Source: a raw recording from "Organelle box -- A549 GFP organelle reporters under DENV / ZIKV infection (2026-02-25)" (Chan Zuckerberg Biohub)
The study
Live A549 human lung adenocarcinoma cells, each well carrying one GFP-tagged organelle marker, were imaged every 6 h on a spinning-disk confocal in two uninfected wells, one Dengue-infected well and one Zika-infected well. The collection allows organelle and cell appearance to be compared between conditions.

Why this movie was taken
It is one of 18 uninfected control fields for this marker (wells A2 and B2); this one is from well B2. It was not chosen for what it shows and may be uneventful. Left panel: GFP-tagged MAP1LC3B, a marker for autophagosomes, as the archive's maximum projection, which may not span the cells' whole depth; it is reduced in size and shown with gamma 0.7 and fixed contrast, so the brightest parts can saturate. Right panel: label-free phase of the same field, one plane, reconstructed from brightfield. There are only 4 frames, at 0, 6, 12 and 18 h after the first; cells can move, divide or detach unseen between them. Scale 0.352 µm per pixel. There is no nuclear or infection channel, and no correction for bleaching, drift or focus was added. Fields of one well may overlap and are not independent replicates.

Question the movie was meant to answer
Without virus, how do the GFP-MAP1LC3B signal and its distribution, and the cells' number, shape and position, compare across the four time points?

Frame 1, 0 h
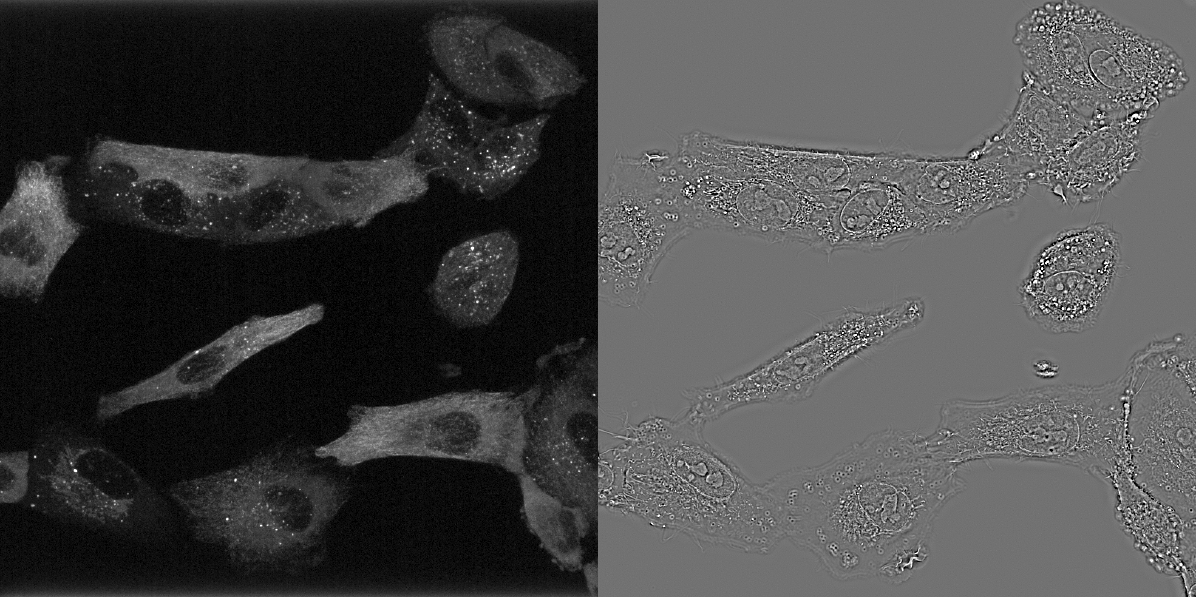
These A549 lung carcinoma cells carry GFP on LC3B, a small protein that moves between two pools. Most LC3B is normally soluble in the cytoplasm. When autophagy runs, a conjugation cascade attaches it to phosphatidylethanolamine on growing autophagosome membranes, concentrating it into puncta. Autophagosomes then fuse with lysosomes, where acid quenches GFP and hydrolases degrade the LC3B trapped inside. Puncta therefore reflect the balance of formation and clearance, so their number alone does not measure flux. Without virus, this field shows how far that balance and the cells themselves drift over 18 h, the baseline for Dengue and Zika wells.

At the start, the cells are subconfluent and mostly spread, some in strips sharing contacts, others alone, including a slender, elongated cell. The topmost pair, two cells with a nucleus each, is rimmed with rounded blebs in phase, so some cortical blebbing is already under way. Nuclei with nucleoli are clear in phase, and I see no obvious mitotic figure. The two LC3B pools differ between neighbours: two strip cells hold a bright diffuse pool, whereas the dimmer strip cells, the lower two cells of the upper cluster and the isolated oval cell stand out for their puncta, so basal autophagy is probably active but uneven. Differences in reporter expression could also contribute. Nuclei exclude much of the signal. Its faintly fibrous texture in elongated cells might reflect LC3B's known microtubule binding (PMC2843706), though this is unconfirmed here.

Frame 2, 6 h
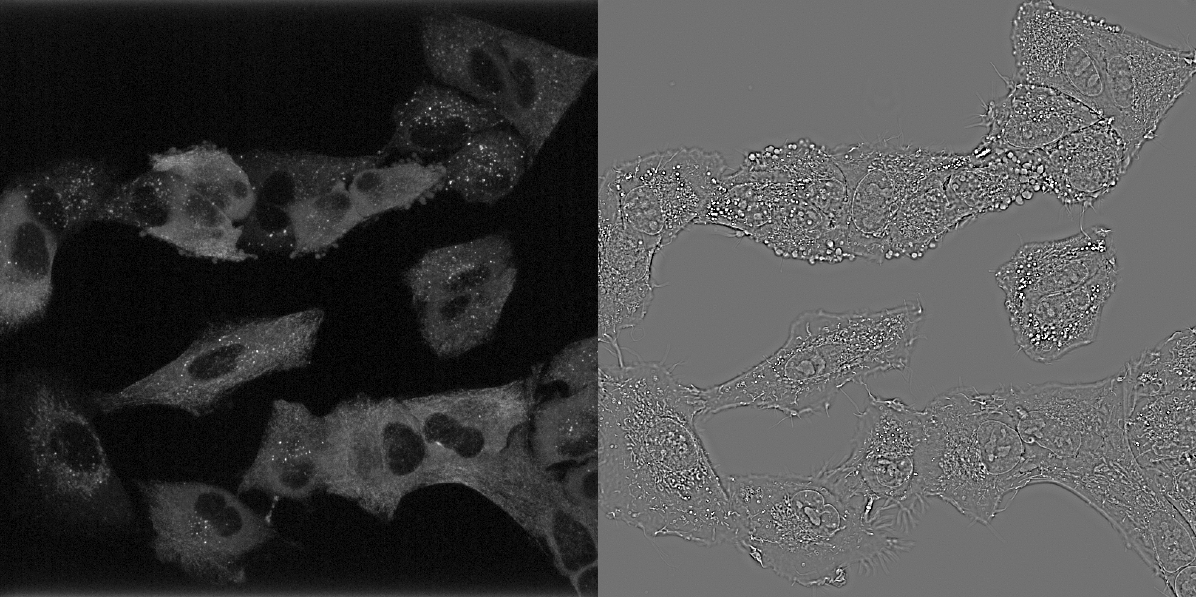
The main event of this interval is probably cell division in the upper strip. Two bright LC3B cells there, each with one nucleus, have become four bright cells in two side-by-side pairs, while the dimmer strip cells between them keep one nucleus each. Their shared brightness marks them as likely daughters that inherited the same reporter level; migration of two equally bright cells to these spots is less likely, but a 6 h gap cannot exclude it. Rounded blebs edge all four, filled with diffuse LC3B, as expected for cytoplasm pushed out where the cortex yields. Blebs are known from cytokinesis and respreading as well as from death (PMC6391022), and the intact nuclei favour the former. In the lower group, a bright cell with one nucleus is likewise replaced by two similar cells with adjoining nuclei, so it may also have divided. The topmost pair already had two nuclei; its cells simply spread and shed part of their blebbed rim.

The slender cell stays near its original position but broadens, which probably reflects actin-driven protrusion and new adhesions. Its dimmer diffuse signal could simply mean thinner cytoplasm. The isolated cell becomes angular and larger, and shows two nuclei with a boundary between them in phase. Its puncta are about as many but dimmer. Bright puncta also decline in other punctate cells, so focus or flattening may contribute alongside faster clearance.

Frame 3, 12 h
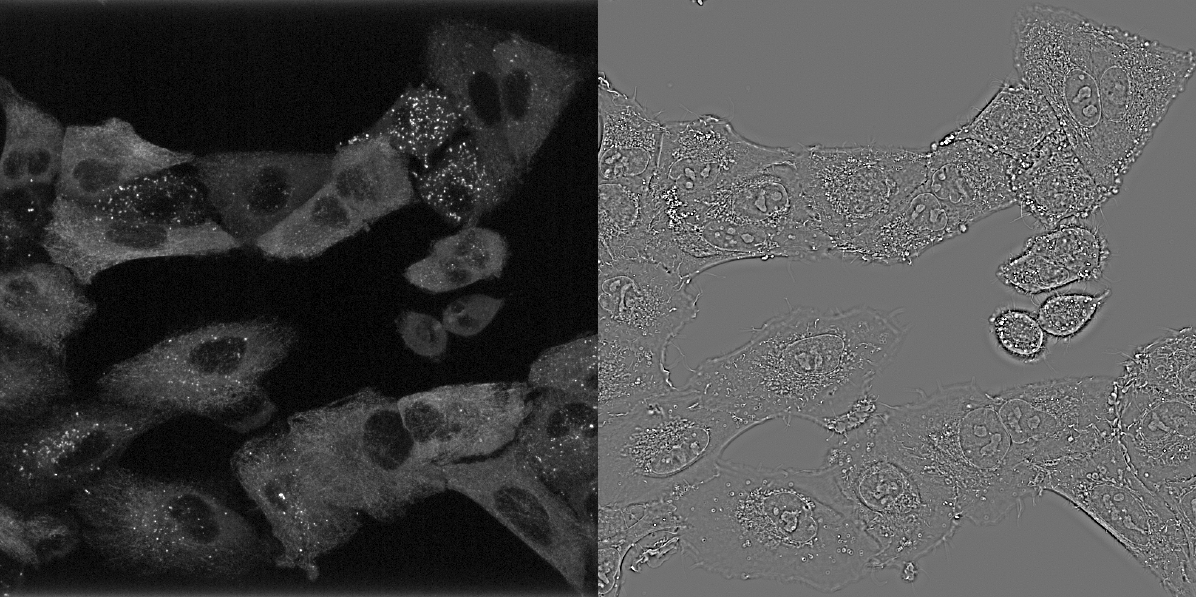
The blebbing cells recover over this interval: all four bright LC3B cells of the upper strip now lie flat with mostly smooth, tapered edges, each with an intact nucleus and nucleoli. This argues against death and fits daughters respreading after division, although no mitosis was caught.

LC3B has shifted toward puncta in two neighbouring upper-cluster cells, where bright spots have roughly doubled since 6 h and also exceed the 0 h level. Their diffuse background is not lower, so the puncta did not visibly drain the soluble pool. Two other dim cells, one in the strip and one in the lower group, also show brighter puncta. The adjacent large cell pair stays mostly diffuse, so a field-wide brightness change cannot explain this. More LC3B may have been conjugated to autophagosomes, or lysosomal clearance may have slowed; focus or cell thickness could contribute.

Where the isolated angular pair lay, there is now an oval body that seems to hold two nuclei, plus two small, touching, compact cells with few puncta. Two nuclei have thus become about four, as expected if both cells divided and the compact pair are recent daughters, but migration remains possible. The formerly slender cell keeps broadening, its puncta still largely perinuclear.

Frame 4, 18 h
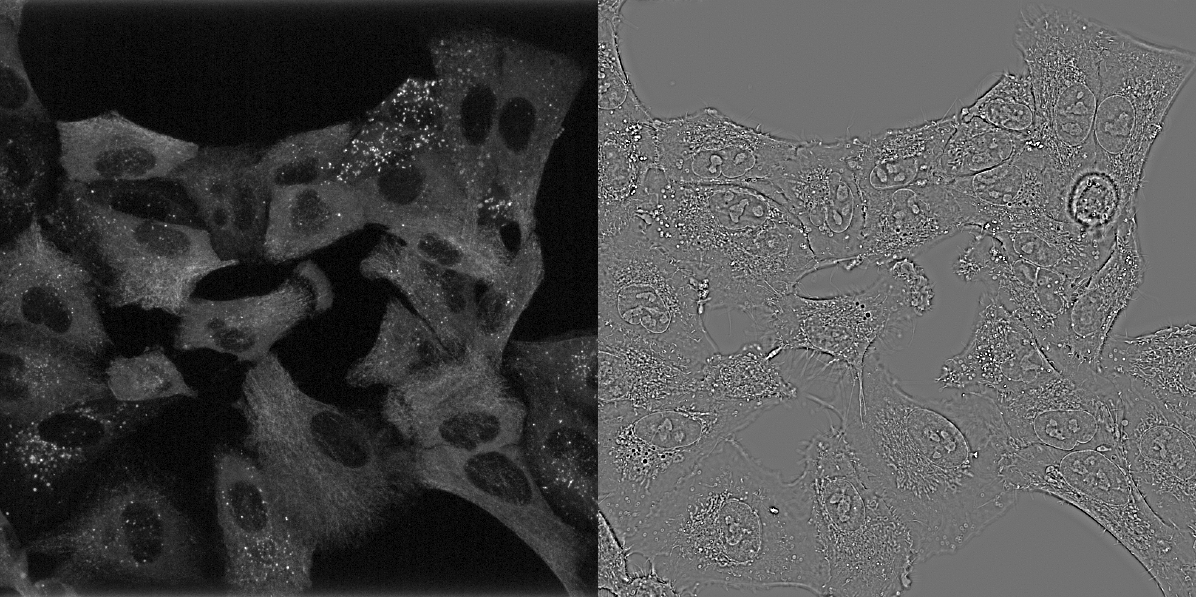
The cells close much of the open space between the upper strip and lower group over these 6 h, through spreading and movement and perhaps further division. The compact pair and its oval neighbour are no longer recognisable; several flat cells, mostly with diffuse LC3B, occupy that area, so the group probably spread, as daughters would, but migration and uncertain identity remain possible. The broad, formerly slender cell is also no longer recognisable. Two smaller cells now stand around its place, so it may have divided, retracted or moved. One of them ends in a curved, ruffled lobe and trails fine projections along another edge in phase, consistent with actin-driven protrusion and retraction fibres.

LC3B stays strongly punctate in part of the upper cluster, in a patch with two nuclei beneath it, while most neighbours remain diffuse, so the 12 h shift persists without spreading widely. The dim strip cell has lost most of its bright puncta, whereas the lower-group cell keeps them, so puncta levels rise and fall cell by cell. Near the patch, one cell is now rounded in phase, about 16 µm across; a tight cluster of bright puncta lies there over little diffuse GFP. That pattern resembles the punctate cells, so it could be one of them, entering mitosis or dying, though the projection may miss its height. Fibrous LC3B in broad cells is clearer, fitting filament association without identifying microtubules.

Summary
GFP-LC3B marks a balance: soluble LC3B is conjugated onto autophagosome membranes as puncta, and lysosomes later quench the GFP and degrade the enclosed LC3B. In these uninfected cells, the balance differed between neighbours throughout. At 0 h, bright diffuse cells lay beside dimmer, punctate ones, probably reflecting both expression and autophagy. By 6 h, two bright strip cells had become four in two blebbing pairs, most simply explained by two divisions; at 12 h all four lay flat with intact nuclei, arguing against death. Two upper-cluster cells became strongly punctate at 12 h, and puncta stayed conspicuous in part of that cluster at 18 h while most nearby cells remained diffuse. Meanwhile, the slender cell broadened from 0 to 12 h, and the isolated group went from two nuclei at 6 h to about four at 12 h, including a compact pair resembling daughters. By 18 h, spread cells occupied much of the open space, and one rounded cell with clustered puncta had appeared in the upper cluster. No mitotic figure was caught, so divisions are inferred.

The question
The movie answers this partly. Without virus, LC3B kept a mixed diffuse and punctate distribution in all four frames. Its clearest change was in the upper cluster at 12 and 18 h, with smaller rises and falls in other dim cells. Nuclei generally stayed dimmer than cytoplasm, unlike the nuclear enrichment of soluble LC3 reported in COS-7 and HeLa cells (PMC2843706). Mean GFP over cell-covered area stayed within about 15% of its starting value, so there was no lasting field-wide brightening or loss. Visible nuclei rose from about 18 to about 30, and cells went from covering roughly half the field to more than three-quarters; two other uninfected fields also filled in. Cells spread, crowded and shifted, with blebbing in the topmost pair from 0 h and in the strip at 6 h. Division probably contributed to the rise, but its share against immigration, and autophagosome formation versus slowed clearance, remain unresolved. These few fields cannot define control variability.

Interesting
1. The two strongly punctate cells at 12 h are neighbours, and puncta-rich cells occupied this area at 0 and 6 h. Sisters might share an autophagic state, or lysosomal clearance might be slow locally. Confidence is high for the clustering, low for kinship. Frequent imaging with lineage tracking, plus bafilomycin and a tandem mCherry-GFP-LC3B reporter, would separate these.

2. The strip's bright cells doubled and blebbed at 6 h, then lay flat at 12 h. This suggests blebbing during late division and respreading; crowding is a weaker alternative. I am fairly sure of the count and the recovery, less sure of each lineage. Imaging every few minutes with actin, histone and caspase reporters would test it.

3. Diffuse LC3B looks fibrous in broad cells, clearest at 18 h. It may bind microtubules, as reported elsewhere (PMC2843706), or be excluded by organelles. Confidence is moderate for the texture, low for its cause. Tubulin co-labelling, nocodazole and a lipidation-deficient G120A mutant would help.

